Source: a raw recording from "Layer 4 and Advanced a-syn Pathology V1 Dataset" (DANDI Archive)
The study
Alpha-synuclein preformed fibrils, which seed Lewy-like aggregates, were injected into mouse primary visual cortex (V1). Neuronal calcium was then imaged in vivo, in layer 4 at 3-6 months after injection and, in another mouse line, at an advanced stage of pathology.

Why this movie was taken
It is one of many runs, visual stimulation or spontaneous, collected to follow V1 activity. It shows live Scnn1a-Cre:GCaMP8s mouse 1158, 3 months after injection; whether it received fibrils or was a control is not stated. The run is labelled DG, read as drifting gratings; stimulus times are not stored. Two-photon GCaMP8s, mainly in layer 4 excitatory neurons, brightens when they fire and does not label aggregates. Left: fluorescence. Right: dF/F of the same field against each pixel's 30th percentile in this clip, 0% (black) to +89% (white); fine speckle is noise and embossed edges are tissue motion. The clip is 150 frames, 0.4 s apart (0-59.6 s), each averaging 4 raw frames at 10 Hz, so faster events are blurred. It is an excerpt (raw frames 876-1475 of 1500), rigidly aligned, lightly smoothed, at fixed contrast. Bleaching is not corrected. Scale is unknown; orientation may be rotated or mirrored.

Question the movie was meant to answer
Which cells in the field, if any, change in calcium signal during the visual stimulation run, when, and are changes shared between cells or separate?

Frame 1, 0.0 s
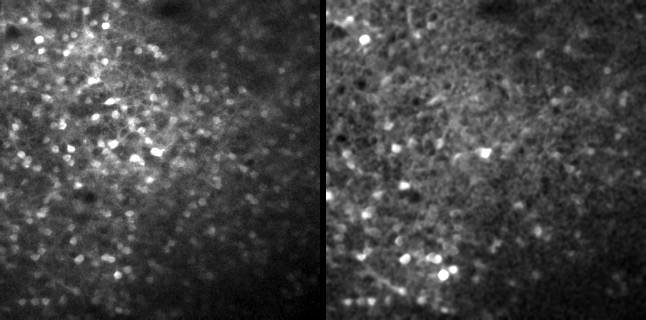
Layer 4 excitatory neurons of mouse V1 are the main labelled cells here, packed as small round somata in a mesh of dendrites and axons (neuropil). Layer 4 is the main cortical target of visual thalamic input, and its cells pass that drive to one another and to the upper layers. When a neuron spikes, calcium enters through voltage-gated channels and GCaMP8s brightens, then dims as calcium is pumped out. In mouse V1, drifting gratings typically recruit sparse subsets of cells tuned to orientation and direction. Seeded alpha-synuclein could disturb that recruitment, but aggregates are not labelled and this animal's treatment is unknown.

The network is already active as the excerpt opens, mid-run. A minority of somata stand far above their own baselines, including a loose group of neighbours in one part of the field and several isolated cells, while many cells that are bright in raw fluorescence show little change. Resting brightness therefore reflects expression, depth or focus as well as activity. The neuropil is also moderately raised across much of the field, suggesting shared input, although uncorrected bleaching could contribute. Some somata appear as rings, as expected for an indicator excluded from the nucleus. The dark gaps are probably blood vessels. Whether a grating is on now cannot be told.

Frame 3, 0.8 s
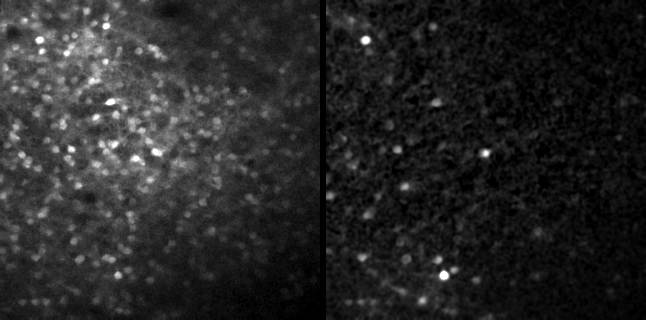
The network is coming down from a shared bout of activity: the neuropil sinks from moderately raised to near baseline across the field within 0.8 s, and most active somata dim with it. Bleaching could not do this so quickly, so the earlier suggestion that it contributed now looks unlikely. The pace fits calcium being cleared and GCaMP8s releasing it once common drive to many axons and dendrites weakens. That drive could be a grating ending or a spontaneous or arousal-linked event. A small focus shift may add to the drop.

Individual cells do not all follow. In the loose group of neighbours, one soma stays near the display ceiling while those around it fade, and two isolated cells also remain high; they probably are still spiking or carry larger calcium loads. One soma in the upper part of the field becomes distinct by 0.4 s and stays raised as the neuropil falls, so some cell-specific activity outlasts the shared component.

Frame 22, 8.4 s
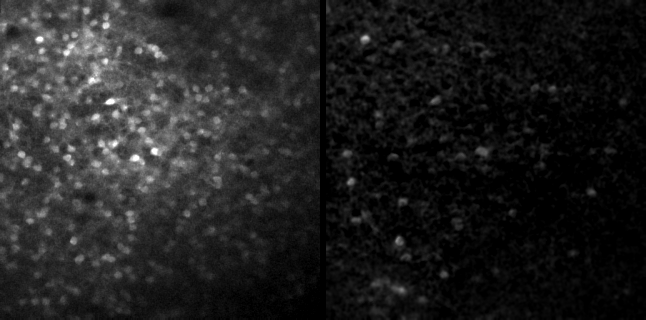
The strongest responders wind down over several seconds, each on its own schedule, but a second shared rise interrupts the decline. The neuropil is near baseline at 2.4 s, climbs across the whole field to about 14% at 4.0 s and is back at baseline by 5.6 s; a weaker rise follows at about 7-9 s. Common drive returning for a second or two would do this.

The brightest soma of the loose group stays near the display ceiling to about 2.4 s, dims, rises again with the field at 4.0-4.4 s, then sinks to a faint trace by 8.4 s. GCaMP8s normally decays well within a second after a few spikes, so this cell probably kept firing and fired again in the shared bout. Its close neighbour brightens by 3.2 s and fades by 6.0 s. Farther away, one soma appears at 3.2 s and is overtaken by an adjacent one that is strongest at 4.4 s; both are gone by 6.0 s. The isolated upper cell stays raised through 4.8 s, fades by 6.0 s and partly recovers from 7.2 s, suggesting renewed firing.

At 2.0 and 6.0 s the upper field is lower than the rest, so the shared signal is not always uniform; local input or tissue motion could explain that.

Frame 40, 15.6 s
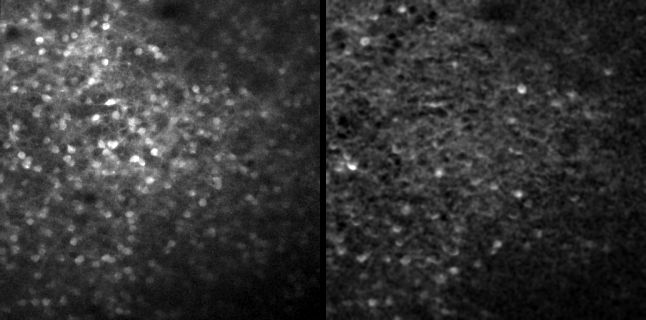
The layer 4 population alternates separate single-cell responses with shared rises: a modest one peaks near 12.4 s, then a quiet moment gives way to a broad, stronger rise. One previously quiet soma begins at 8.8 s, peaks at 9.6 s with no matching neuropil rise, sinks to a modest level by about 12 s, then has a second, smaller rise at 12.4-12.8 s as the neuropil peaks. It therefore probably fired a strong burst alone and a weaker one during the shared bout. Three other somata in the lower field are strong together at 12.0 s: two of them start near 11 s and the third joins by 12.0 s, and all fade by 14.4 s. They probably share input or tuning, but one coincidence cannot establish this.

At 14.4 s almost every cell and the neuropil sit at or below baseline. By 15.6 s the neuropil is raised almost everywhere, and a different set of somata stands out, including a near neighbour of the now-faded 9.6 s cell. Common drive, from a grating or arousal, could explain this. Embossed somata show a small sideways tissue offset, but practically every cell and patch of neuropil brightens together by about a third, which sideways motion or a focus change would not readily produce.

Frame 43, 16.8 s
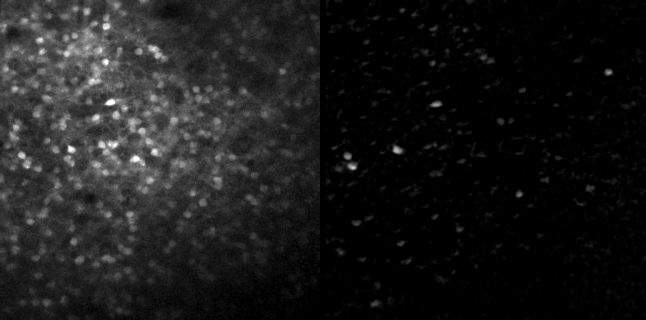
The field-wide rise collapses while a small set of layer 4 neurons stays active, so shared and cell-specific signals separate again. The neuropil is still raised at 16.0 s, partly lower at 16.4 s, and at or below baseline almost everywhere by 16.8 s. Withdrawal of common input and calcium clearance can account for this: jGCaMP8s fluorescence half-decays in about 0.2 s in fly visual neurons (PMC10060165), so one 0.4 s step can remove most of a signal once firing stops. A global brightness change is not excluded.

The active set also turns over. Several somata prominent at 15.6 s fade to little or nothing, whereas one near the left edge stays bright and its adjacent neighbour becomes distinct by 16.4 s. One cell to their right and an isolated cell in the far upper right brighten by 16.0 s, and an elongated soma strengthens through 16.4 s; all three outlast the neuropil. These somata probably fired during the shared bout, perhaps through common drive, but their staggered onsets argue against the background alone creating their signals.

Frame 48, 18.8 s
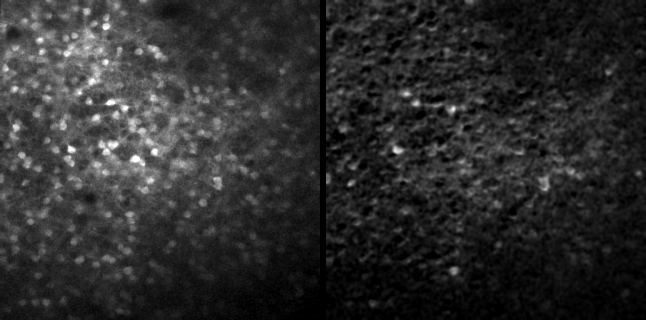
The layer 4 network passes through a near-silent trough and then enters another field-wide rise, with mostly different somata standing out. The survivors of the last bout fade by 17.6 s, as expected if their firing stopped and calcium was cleared. One soma in the lower right-central field, active earlier at 9.6 s, appears faintly at 17.6 s, is strongest around 18.0 s and is lost by 18.8 s; a second lower soma flickers with it at 18.0 s.

The neuropil begins to lift at 18.0 s, mainly in the right and lower field, spreads by 18.4 s and jumps everywhere by 18.8 s. Three upper-central somata, an irregular one farther right and one low in the field now stand out, while the cell right of the left-edge pair, faded at 17.6-18.0 s, brightens again. It probably resumed firing; the pair itself does not return to its earlier strength. Common input to differently tuned cells could explain this. Embossing shows that the tissue is slightly displaced, but by a similar amount in the trough at 17.6 s and the rise at 18.8 s, so that displacement did not create the rise.

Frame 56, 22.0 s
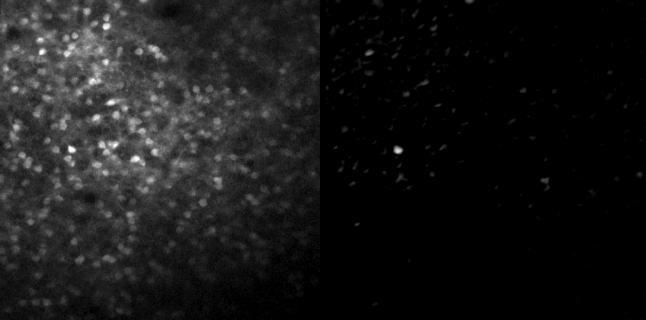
This shared bout winds down, but one layer 4 neuron keeps its calcium high throughout, the clearest separation yet of a single cell from the field. The resumed cell to the right of the left-edge pair reaches the display ceiling by 19.2 s, stays there through 21.6 s and is only slightly dimmer at 22.0 s. A single brief burst should decay sooner, so it probably fired repeatedly. A preferred grating could do this, but so could ongoing spontaneous drive.

Other cells follow different schedules. The three upper-central somata and the low one fade by about 20.0 s. A left-edge soma peaks near 20.0-20.4 s, with a weaker cell below it, and both are lost by 21.6 s. The irregular soma persists, fading by 22.0 s.

The neuropil dips at 20.4 s, recovers at 20.8 s, then sinks to or below baseline by 22.0 s, the upper left last. The shared drive therefore fluctuates within the bout before it is withdrawn, while the dominant cell ignores its final fall.

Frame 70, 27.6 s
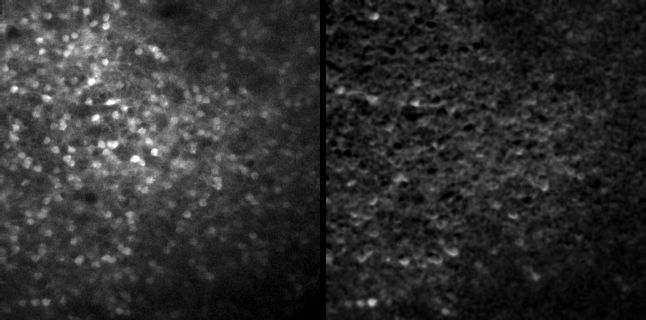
The one dominant layer 4 neuron finally winds down, and activity passes to other cells in separate turns. It stays near the display ceiling at 22.8 s, is modest by 24.0 s and gone by 25.6 s, probably as its firing wanes and calcium is cleared. A close neighbour becomes clearer at 22.8 s and outlasts it, so even adjacent cells keep different schedules.

A shared rise spans 23.2-24.8 s. It is strongest at first in the lower left, where at 23.6-24.0 s many somata rise together with the local neuropil, some as rings, and it evens out across the field by 24.4 s. Most of those somata fade by 24.8 s, suggesting brief input that reached that zone most strongly. By then two cells farther right stand out, and a lower-field soma strengthens and persists to 25.6 s. A left-edge soma flares at 25.6 s while the neuropil is low, then is gone by 26.8 s, when the field is almost silent.

The neuropil is broadly raised again at 27.6 s. Crescent-shaped somata show a small tissue displacement, but cells and neuropil brighten together almost everywhere, so common drive is the likelier cause. One compact soma in the bottom-left row is a clear new response within it.

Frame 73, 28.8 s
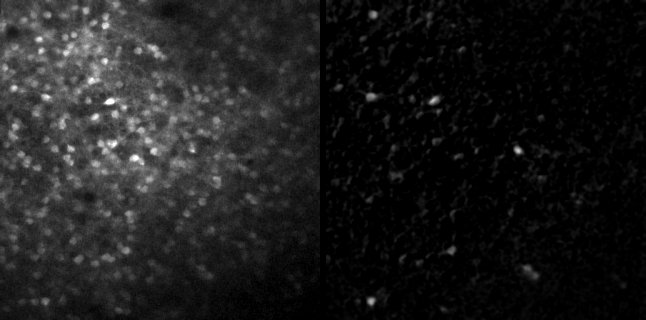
The field-wide rise ends within two steps, exposing a sparse set of layer 4 neurons with their own calcium signals. The neuropil strengthens at 28.0 s, is already lower at 28.4 s and is at or below baseline almost everywhere by 28.8 s, a pace that withdrawn common input and calcium clearance can explain. So far, field-wide maxima have tended to fall near multiples of about 4 s, including those near 4, 12, 16, 24 and 28 s, which hints at a regular external drive such as repeated gratings.

One right-central soma is the clearest new responder: indistinct at 27.6 s, it nears the display ceiling at 28.0 s, holds through 28.4 s and is dimmer by 28.8 s, consistent with a short burst of spikes followed by calcium clearance. The compact bottom-left soma, a top-left soma, another upper-left one and a closely spaced lower-right pair also outlast the neuropil. A lower-field soma that was crescent-shaped at 27.6 s becomes compact before fading, so motion had probably distorted a real response there. These overlapping responses could reflect shared drive, but their unequal onsets and decays show separate firing histories.

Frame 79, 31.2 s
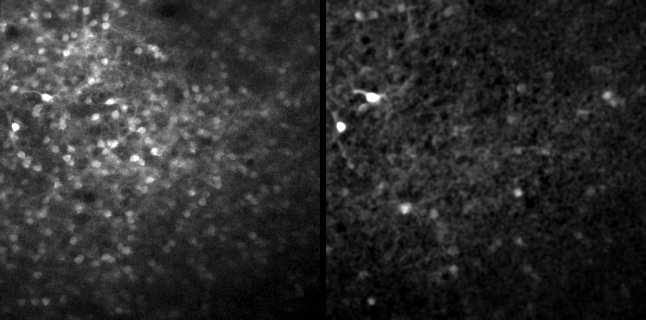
The layer 4 network dips briefly into near-silence, then two neurons near the left edge produce the strongest paired response so far. The 28.8 s survivors fade at different rates: the right-central and bottom-left somata are still visible at 30.0 s, when the neuropil lifts weakly, but almost everything is dark at 30.4 s.

By 30.8 s the two left cells rise together to about 50% above baseline, in the same step in which the neuropil climbs out of its dip to just above baseline. By 31.2 s both somata reach the display ceiling and stand out in raw fluorescence. The upper one had already responded near 28 s, so it was recruited again. Thin processes light up with them, probably dendrites into which spikes backpropagate and open calcium channels. Such signals suggest strong burst firing, perhaps from shared input, though one coincidence cannot show that they are connected.

A lower-left soma and an upper-right cluster are clear by 31.2 s as the neuropil rises field-wide. Embossing at 30.8 s indicates a small tissue displacement, but the two cells' large, selective rise cannot come from it.

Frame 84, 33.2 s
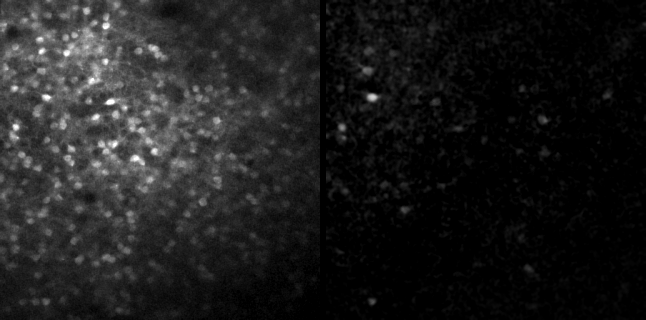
The two left-edge neurons wind down from their burst, and their processes lose signal while the cell bodies still look very bright. The dendrite-like processes peak at 31.2 s and have lost about two thirds of their excess by 32.0 s. Thin processes have more membrane per volume and usually clear calcium faster, but both somata are at the top of the display until about 32 s, so an early fall in the cell bodies would be hidden and the order is uncertain. The pair then diverges: the lower-left cell is only modest by 33.2 s, whereas the upper one is still clearly raised, suggesting a larger calcium load or continued spikes.

The neuropil peaks at 32.0 s, after the pair reached its ceiling, but it had begun rising in the same step as the pair. Both are therefore compatible with one shared input, with the pair responding more steeply. The bottom-left soma peaks with the neuropil and then fades. The background declines in graded steps over 32.4-33.2 s to baseline, as expected from weakening drive and calcium clearance. At 33.2 s a soma just above the upper cell newly emerges against this quiet field, so its signal is probably its own.

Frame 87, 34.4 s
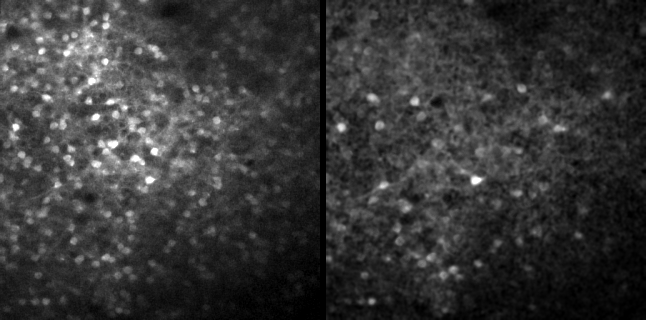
The layer 4 network goes from near-silence into another broad rise, with many new neurons joining. At 33.6 s the upper cell of the left-edge pair, its weaker partner and a few faint somata stand out; the soma that had just emerged above them is already fading, so its turn was brief. The neuropil lifts across the left, central and lower field by 34.0 s and strengthens nearly everywhere by 34.4 s. The upper cell stays raised, and the lower one brightens again at 34.4 s, probably after renewed spikes.

One central soma, faint at 34.0 s, reaches the display ceiling at 34.4 s and becomes conspicuous in raw fluorescence, with a dendrite-like process lit beside it. This probably reflects a spike burst with backpropagation. A lower-left soma with its own process, several upper-left cells and a lower-field group also strengthen, consistent with shared drive.

A bright elongated soma dims below baseline while nearly all other cells brighten. It may have slipped out of plane or paused its own firing; one contrary cell does not show that the whole field changed focus.

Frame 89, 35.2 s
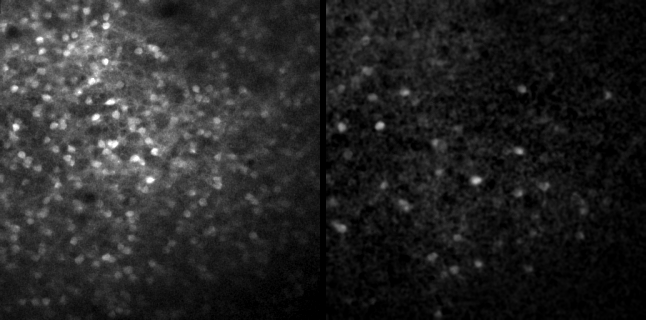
The shared rise collapses, and a sparse set of layer 4 neurons keeps its own calcium signals. The neuropil drops sharply by 34.8 s and a little further by 35.2 s. The elongated soma that had dipped below baseline recovers at the first drop, so it moves opposite to the field; a pause in its own firing or a local slip out of plane fits this better than a change of focus everywhere.

The central cell still nears the display ceiling at 34.8 s and is dimmer but strong at 35.2 s, while its dendrite-like process has nearly vanished. The lower-left cell also loses its process as its soma dims. The upper cell of the left-edge pair finally winds down by 35.2 s.

Other cells rise against the falling background, which points to their own firing: a left-central soma strengthens by 34.8 s and stays high, and a right-central and a left-edge soma become clear by 35.2 s. In the upper left, one soma fades as a close neighbour brightens, so nearby cells again take separate turns.

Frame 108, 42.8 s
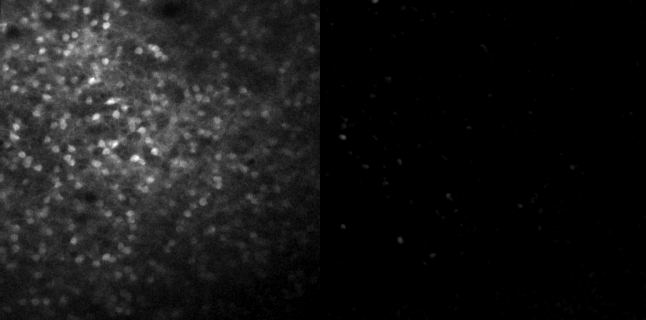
The layer 4 network moves through two troughs around a strong shared rise, while individual neurons keep taking their own turns. The central cell stays strong at 36.4 s, then fades through 37.6 s as its burst winds down, and a soma to its left has a separate brief turn at 36.4 s. At 37.6 s the neuropil is at or below baseline, yet one left-edge soma reaches the display ceiling. Neither shared input nor a field-wide brightness change explains that, so it probably fired its own burst; it is lost by 39.2 s and weakly back at 41.6 s.

The field is dimmest at 38.4 s, then jumps within about a second to a peak at 39.6 s, when nearly every cell and the neuropil are raised by about a third over the trough. This abrupt, general recruitment, close to the recurring 4 s spacing of earlier maxima, fits a common drive such as a grating. A lower-left soma, modest at 39.2 s, hits the ceiling at 40.4 s and outlasts the background, fading by 42.8 s. An upper-left pair follows a similar course, while a lower left-edge soma seen at 35.2-36.4 s returns at 41.6 s, probably after renewed spiking.

By 42.8 s almost everything is dark again, as drive and calcium fall away.

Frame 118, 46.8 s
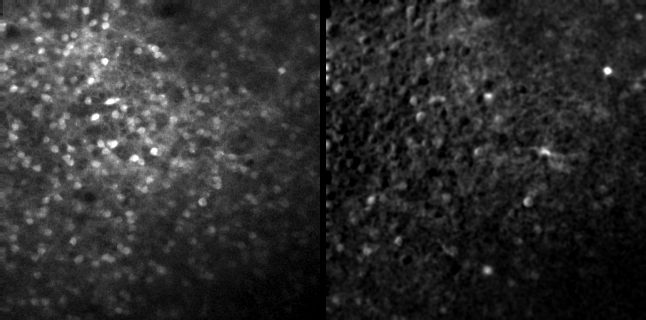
The layer 4 network climbs out of the trough in stages, with brief single-cell turns along the way. Almost everything is still dark at 43.6 s. The neuropil lifts weakly at 44.0 s and across the field at 44.4 s, settles to a lower level strongest in the lower left by 44.8-45.2 s, and then builds in the upper field to a larger rise at 46.8 s. A central soma flickers at 44.4 s with the first lift. Embossing shows small sideways displacement of the tissue, which cannot by itself lift a whole field, though any movement of the animal would add arousal to a possible grating response.

A lower-right soma peaks at 45.2 s and a low one is bright from 45.2-45.6 s through 46.8 s over a weak background, the latter probably from repeated firing. The elongated soma brightens and fades, but its earlier contrary behaviour makes that response hard to interpret.

A far-right soma, first distinct at 46.0 s, reaches the display ceiling at 46.8 s and becomes conspicuous in raw fluorescence, as expected for a strong burst. A right-central cell follows a similar course: thin processes are faintly visible at 46.0 s, then its centre brightens with them, probably a soma and dendrites sharing spike-driven calcium. An upper-central soma also joins by 46.8 s.

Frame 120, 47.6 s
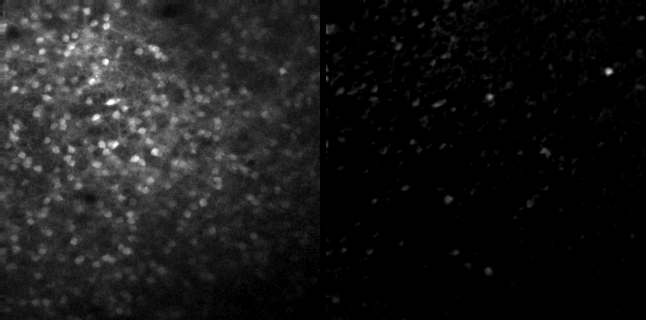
The shared rise ends in two steps, leaving a few layer 4 neurons with fading calcium signals of their own. The embossing mostly disappears by 47.2 s as the tissue settles, yet the neuropil is still raised, especially in the upper field, so sideways displacement alone did not create this rise. By 47.6 s the neuropil is at or below baseline almost everywhere and the raw field is dimmer, a speed compatible with loss of common input and fast indicator decay, although a global brightness change is not excluded.

The right-central cell loses its processes by 47.2 s, before that collapse, while its centre dims more slowly. The far-right soma stays the strongest throughout, and the upper-central one holds to 47.2 s before dimming; both probably had larger calcium loads or later spikes. The low and lower-right somata wind down. One lower-central soma, weak earlier, remains visible as its surroundings darken, suggesting a small response of its own.

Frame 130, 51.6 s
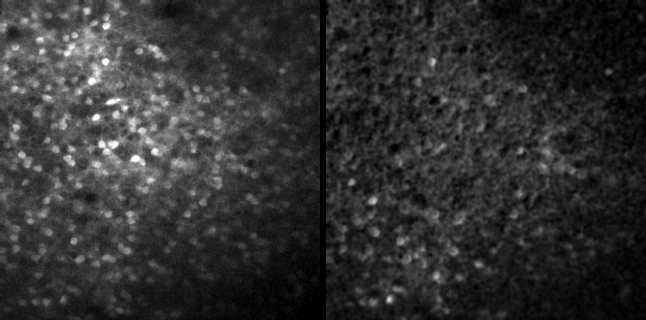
Two layer 4 neurons dominate the trough before activity passes through a short shared rise and then to another, broader one. The upper-central soma, dimmer at 47.6 s, brightens strongly by 48.0 s and stays conspicuous at 48.4 s while almost everything else is dark, so it probably fired again. It then winds down. The far-right soma stays bright to 48.8 s and is weak by 49.6 s, as its calcium clears without an obvious second burst.

A brief neuropil rise covers much of the field at 49.2 s. By 49.6 s it survives mainly in the lower left, with several somata there, and at 50.0 s the field is at its dimmest for this interval. Two lower-left cells then appear faintly at 50.4-50.8 s, while the neuropil around them is still near baseline, and are strong by 51.2-51.6 s. They precede the field-wide lift by about one step, perhaps because they are more excitable or receive input earlier.

At 51.6 s many lower-left neighbours and a newly bright upper soma join, consistent with shared input. The elongated soma again falls below its surroundings as they brighten, as at 34.4 s, so it remains an exception to the shared rise.

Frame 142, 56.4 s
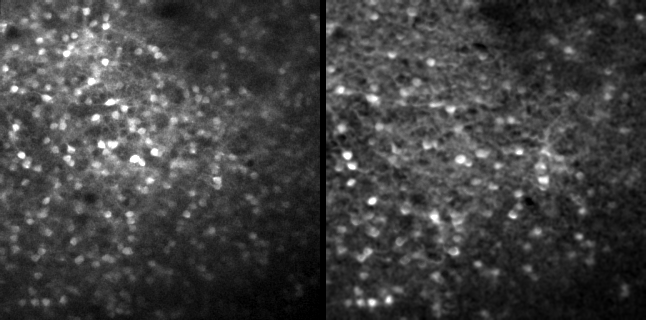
The layer 4 network stays in a sustained raised state and recruits more cells than at any earlier time. The neuropil peaks at 52.0 s, dips only partly at 52.4 s and then stays well above baseline for the next four seconds, with a shallow low at 54.4 s and its highest level of this interval at 56.4 s. The deep troughs that separated earlier bouts are missing, so common drive probably persists or an aroused state is added to it.

A tight left-edge group stays active and its members trade dominance. One upper and one lower cell lead at 52.4 s, the two lower cells are strongest at 53.2 s, all four are bright at 54.0 s, and the upper one is at the display ceiling at 55.6 s. Repeated firing on unequal schedules probably explains this better than one shared burst decaying.

Many lower-left somata respond at 53.6-54.0 s, when their local neuropil is higher than that of the upper left; the upper left then rises by 54.8 s as they fade, so the weight of activity shifts between zones. By 56.4 s somata light up across the field, including the whole bottom-left row. Processes beside the right-central cell brighten again with somata below them, suggesting renewed spiking. Shared drive is likely, whether from gratings, arousal or both.

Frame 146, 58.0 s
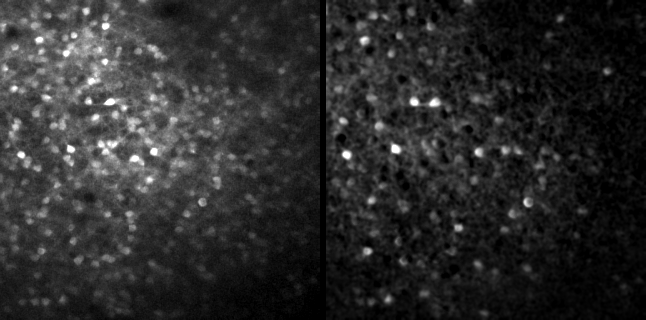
The broad recruitment eases over about 1.5 s and hands over to a sparser set of layer 4 neurons, but the field does not return to silence. The neuropil falls steadily from 56.8 s to about a third of its peak at 58.0 s, when it is still raised in the upper left and low in the right and lower field. This graded decline fits weakening shared input and calcium clearance. The bottom-left row and a lower-central soma stay bright through 57.2 s and fade by 58.0 s. The right-central somata and their processes dim together, while the upper left-edge cell remains strong throughout, probably still firing.

Other cells rise as the background falls. A left-central soma reaches the display ceiling at 57.6 s; it is the neuron that dominated the field at 19-23 s, so it has been recruited again. An upper-central pair, one of them the elongated soma, strengthens through 58.0 s, probably firing separately from the field. A ring-shaped soma at lower right is the cell that burst alone at 9.6 s. Its site stayed near baseline during the shared rise while its surroundings brightened, then it jumped by 58.0 s, so it probably fired as the others stopped.

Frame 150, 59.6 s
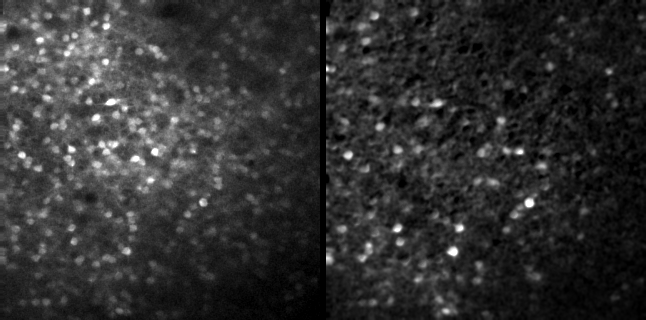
The layer 4 network hands activity to its lower field as the previous responders wind down. The left-central soma stays at the display ceiling to 58.8 s, then is modest by 59.6 s, and the upper-central pair fades with it, as expected when firing wanes and calcium is cleared. The upper left-edge cell dims only slightly.

One lower-field soma, barely visible at 58.0 s, is bright by 58.4 s and near the ceiling from 58.8 s to the end, probably through repeated spiking. It leads a regional rise in the lower-left neuropil and somata that peaks around 59.2 s, when that zone roughly doubles while the upper left stays level, suggesting input weighted toward the lower left. Another soma there flares at 59.2 s and outlasts it.

The ring-shaped lower-right soma becomes filled and brighter to the end, a second strong response from the cell that burst at 9.6 s. The excerpt ends with shared and separate activity still overlapping, in a field more active than at most earlier moments; no single response can be tied to a particular grating without stimulus times.

